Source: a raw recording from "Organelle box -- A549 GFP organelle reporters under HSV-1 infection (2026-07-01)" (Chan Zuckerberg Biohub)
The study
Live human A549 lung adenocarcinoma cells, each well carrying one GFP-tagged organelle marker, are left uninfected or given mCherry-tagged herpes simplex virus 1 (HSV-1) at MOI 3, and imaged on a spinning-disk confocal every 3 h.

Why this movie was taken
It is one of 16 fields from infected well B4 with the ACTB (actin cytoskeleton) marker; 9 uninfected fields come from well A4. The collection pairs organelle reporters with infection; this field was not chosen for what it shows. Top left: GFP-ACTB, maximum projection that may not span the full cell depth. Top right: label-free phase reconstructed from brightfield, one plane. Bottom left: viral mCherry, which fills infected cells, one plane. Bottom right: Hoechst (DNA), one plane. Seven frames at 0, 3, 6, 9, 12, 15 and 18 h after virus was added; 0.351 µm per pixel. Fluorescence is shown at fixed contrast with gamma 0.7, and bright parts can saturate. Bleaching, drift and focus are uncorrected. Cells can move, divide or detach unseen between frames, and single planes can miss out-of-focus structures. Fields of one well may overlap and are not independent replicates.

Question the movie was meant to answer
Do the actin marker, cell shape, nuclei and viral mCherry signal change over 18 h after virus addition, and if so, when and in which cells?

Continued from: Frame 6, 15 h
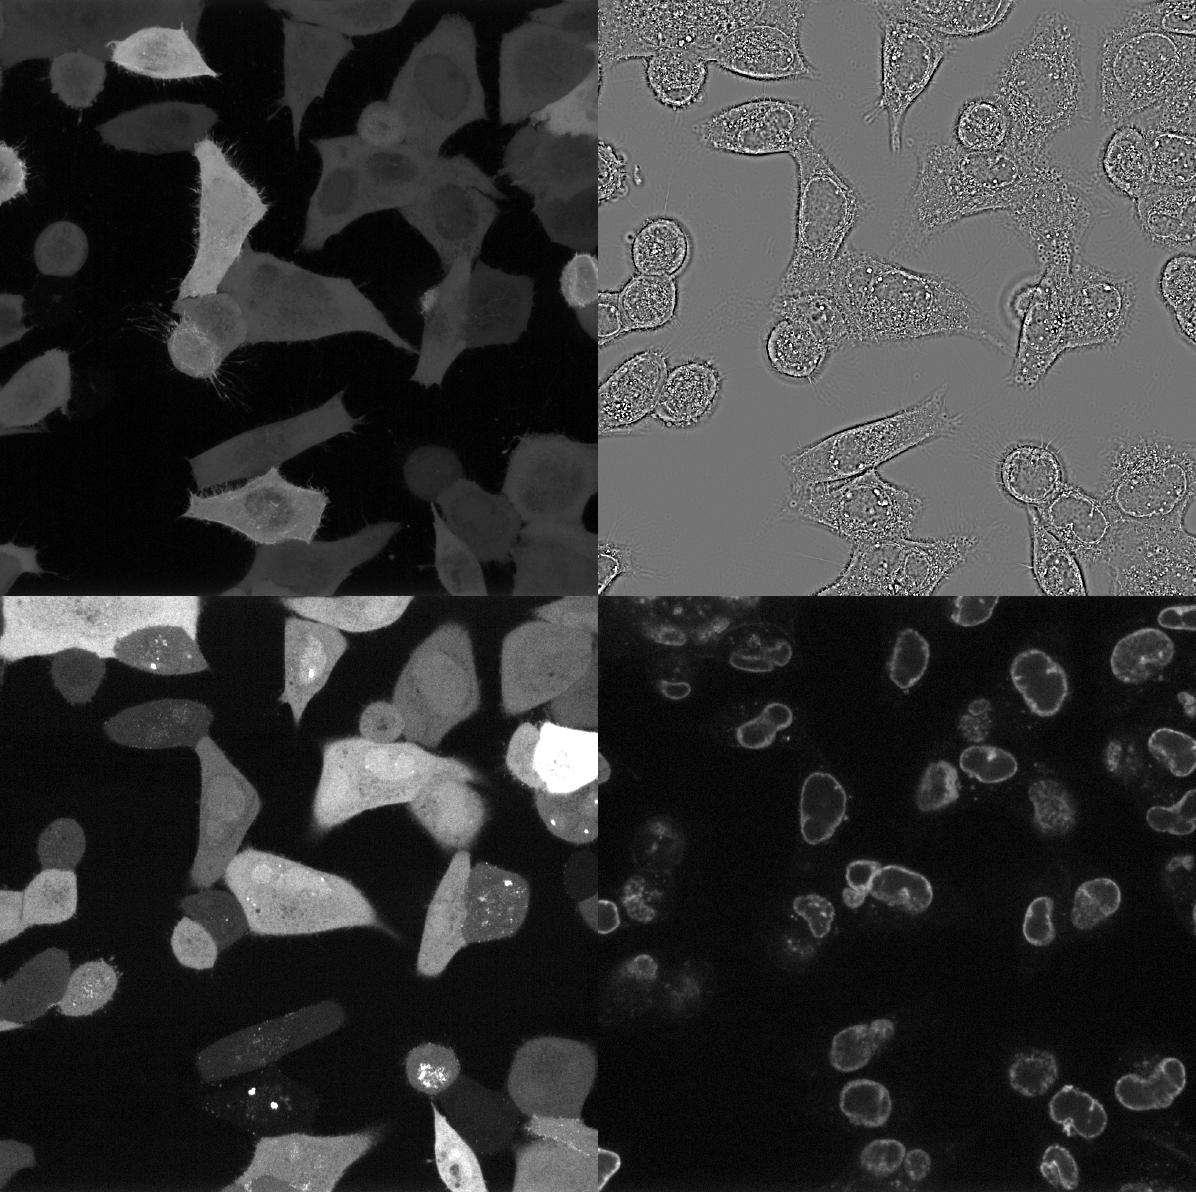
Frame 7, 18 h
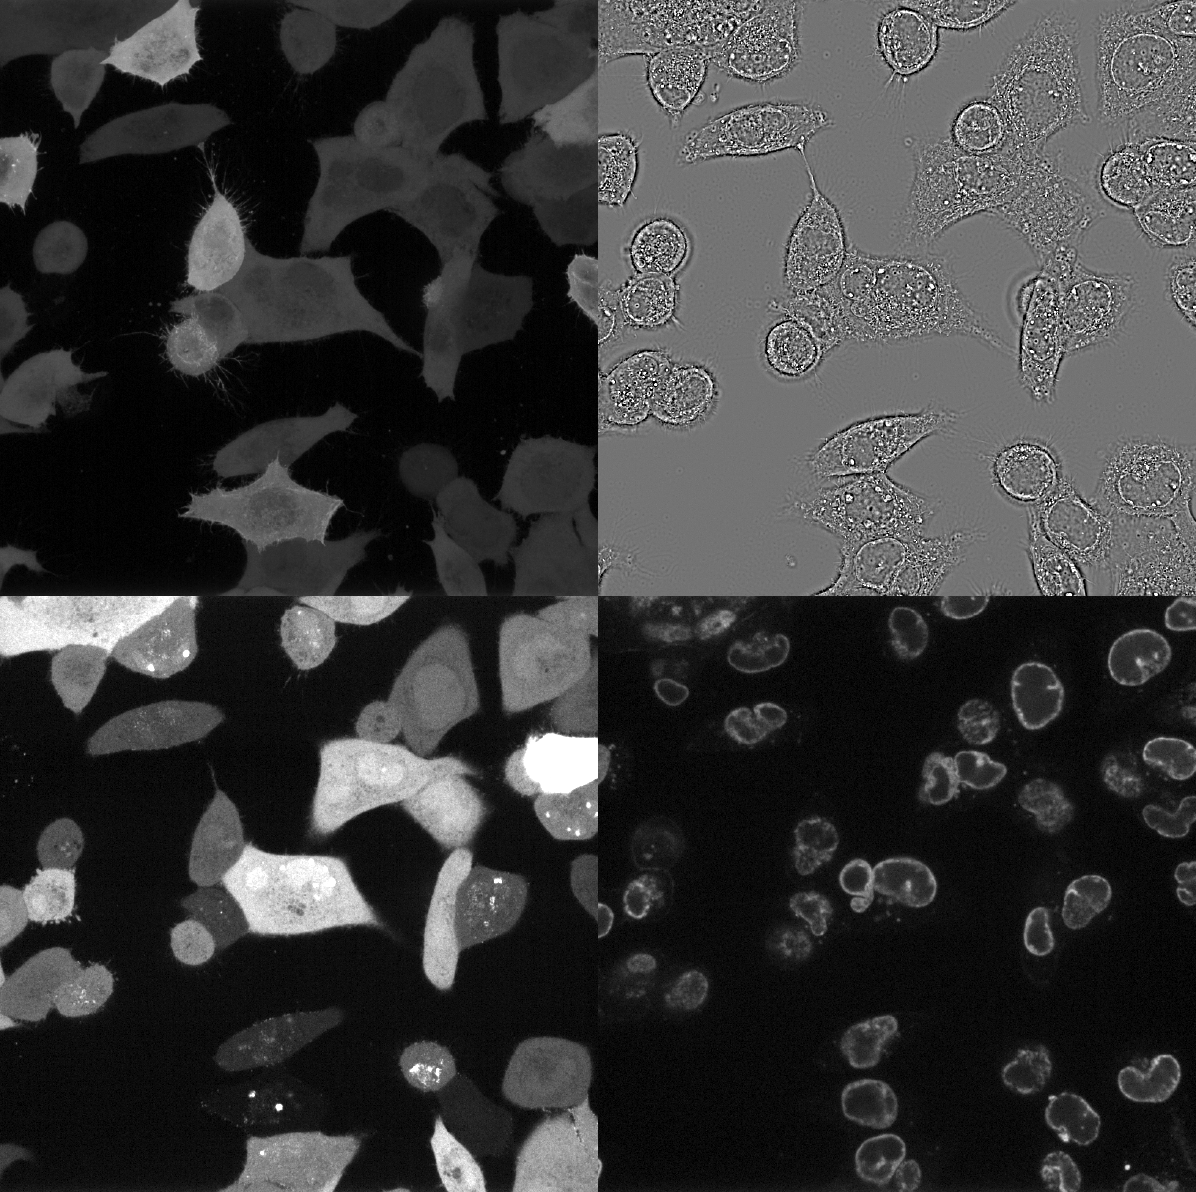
Viral protein is still accumulating in some cells at 18 h, but has levelled off in others. The central triangular cell gains most: its mCherry is brighter throughout, with bright rounded patches over the large nucleus and a strong signal over the small one beside it. The protein is probably concentrating in or between replication compartments, but its identity is unknown. The stretched leading cell has almost stopped brightening, while its right-hand neighbour has caught up with it across a boundary that is still visible. Output remains uneven: the polygonal cell with large puncta keeps a faint background, and a lower-right neighbour stays dim.

Shape also keeps changing in both directions. The kite-shaped cell has contracted into a spiky teardrop on a retraction fibre with little change in mCherry, and the tailed cell at the top has rounded. Meanwhile, the GFP-ACTB-rich cell at upper left has spread as its mCherry rose, and the polygonal cell has spiky, concave edges, consistent with tension between adhesions.

The kite cell's nucleus is smaller and crumpled again as the cell contracts, so flattening explains part of its earlier size, while the enlarged nucleus in the upper right stays large and smooth. Many other nuclei keep a Hoechst rim. Most cells remain attached, so widespread lysis has not begun.

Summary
A549 cells hold their shape by balancing actin protrusion and adhesion against myosin tension. HSV-1 must enter, deliver its DNA to the nucleus and express its genes before mCherry appears. At 0 h the cells formed a spread sheet. Margins had begun to retract by 3 h, and by 6–9 h most cells had contracted into ovals, teardrops or spindles, leaving spikes and retraction fibres; cell cover fell from about 82% to 42% of the field. mCherry was just detectable in one contracting cell at 3 h, faint in several at 6 h, filled many by 9 h and was present in most by 12 h; by 18 h it was still rising in some cells and had levelled off in others. Chromatin, first seen as a sharp rim in a few nuclei at 6 h, surrounded dim interiors in many by 9–15 h, probably because viral replication compartments displaced it. Shape did not follow a one-way collapse: cells rounded, re-spread and contracted again, some while strongly expressing mCherry, presumably through shifting contractility and adhesion. Most late-stage cells remained attached, so infection had not produced widespread lysis by 18 h.

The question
Largely answered. Viral expression clearly changes: mCherry is undetectable at 0 h, at the detection limit in one cell at 3 h, faint in several at 6 h, then climbs in most cells, although a few stay dim. Nuclear remodelling is also clear: measurable nuclei with a Hoechst rim rise from 3% at 0 h to 23% at 9 h and about 60% at 15–18 h, against no more than 14% at any time in two uninfected fields. Actin and shape change from 3 h and strongly by 6 h, as broad lamellae give way to spikes, retraction fibres and, in a few cells, transient bundles. The two uninfected fields do the opposite, spreading to near-complete cover, gaining nuclei and showing mitotic figures, which none of these infected frames shows. A second infected field contracts on the same schedule. The contraction therefore goes with the infected well, although only one well of each kind was compared. Within this field it precedes clear mCherry in many cells and does not follow its level, so its viral trigger is not identified.

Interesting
1. Infected cells may fuse. The leading stretched cell holds one nucleus at 3 h but a rimmed and a textured nucleus at 6 h, and between 9 and 12 h the central cell takes in a small neighbour's nucleus while nearly doubling its area. mCherry is even across both nuclei each time (moderate confidence; overlap remains possible). By contrast, the stretched cell and its right-hand neighbour match in mCherry by 18 h across a visible boundary, so the neighbour more likely caught up. A membrane dye, photoactivated cytoplasmic marker and faster imaging would test this.

2. mCherry takes two forms: diffuse filling, or large puncta over a faint background, which persist from 9 to 18 h in some cells. The difference is clear; its meaning is not. Puncta could be assembly sites, lysosomes or aggregates. Identifying the tagged protein and staining for capsids, Golgi and lysosomes would help.

3. GFP-ACTB dims by 15–18 h. Median signal over cells falls about 37% from 0 to 18 h here and in a second infected field, but only 10–14% in two uninfected fields, so bleaching alone is unlikely. HSV-1 cleaves host mRNA through its vhs protein and reduces host transcription (PMC7925104), which could limit replacement of the reporter, but changed cell thickness also affects the measure. A virus lacking vhs would test this.

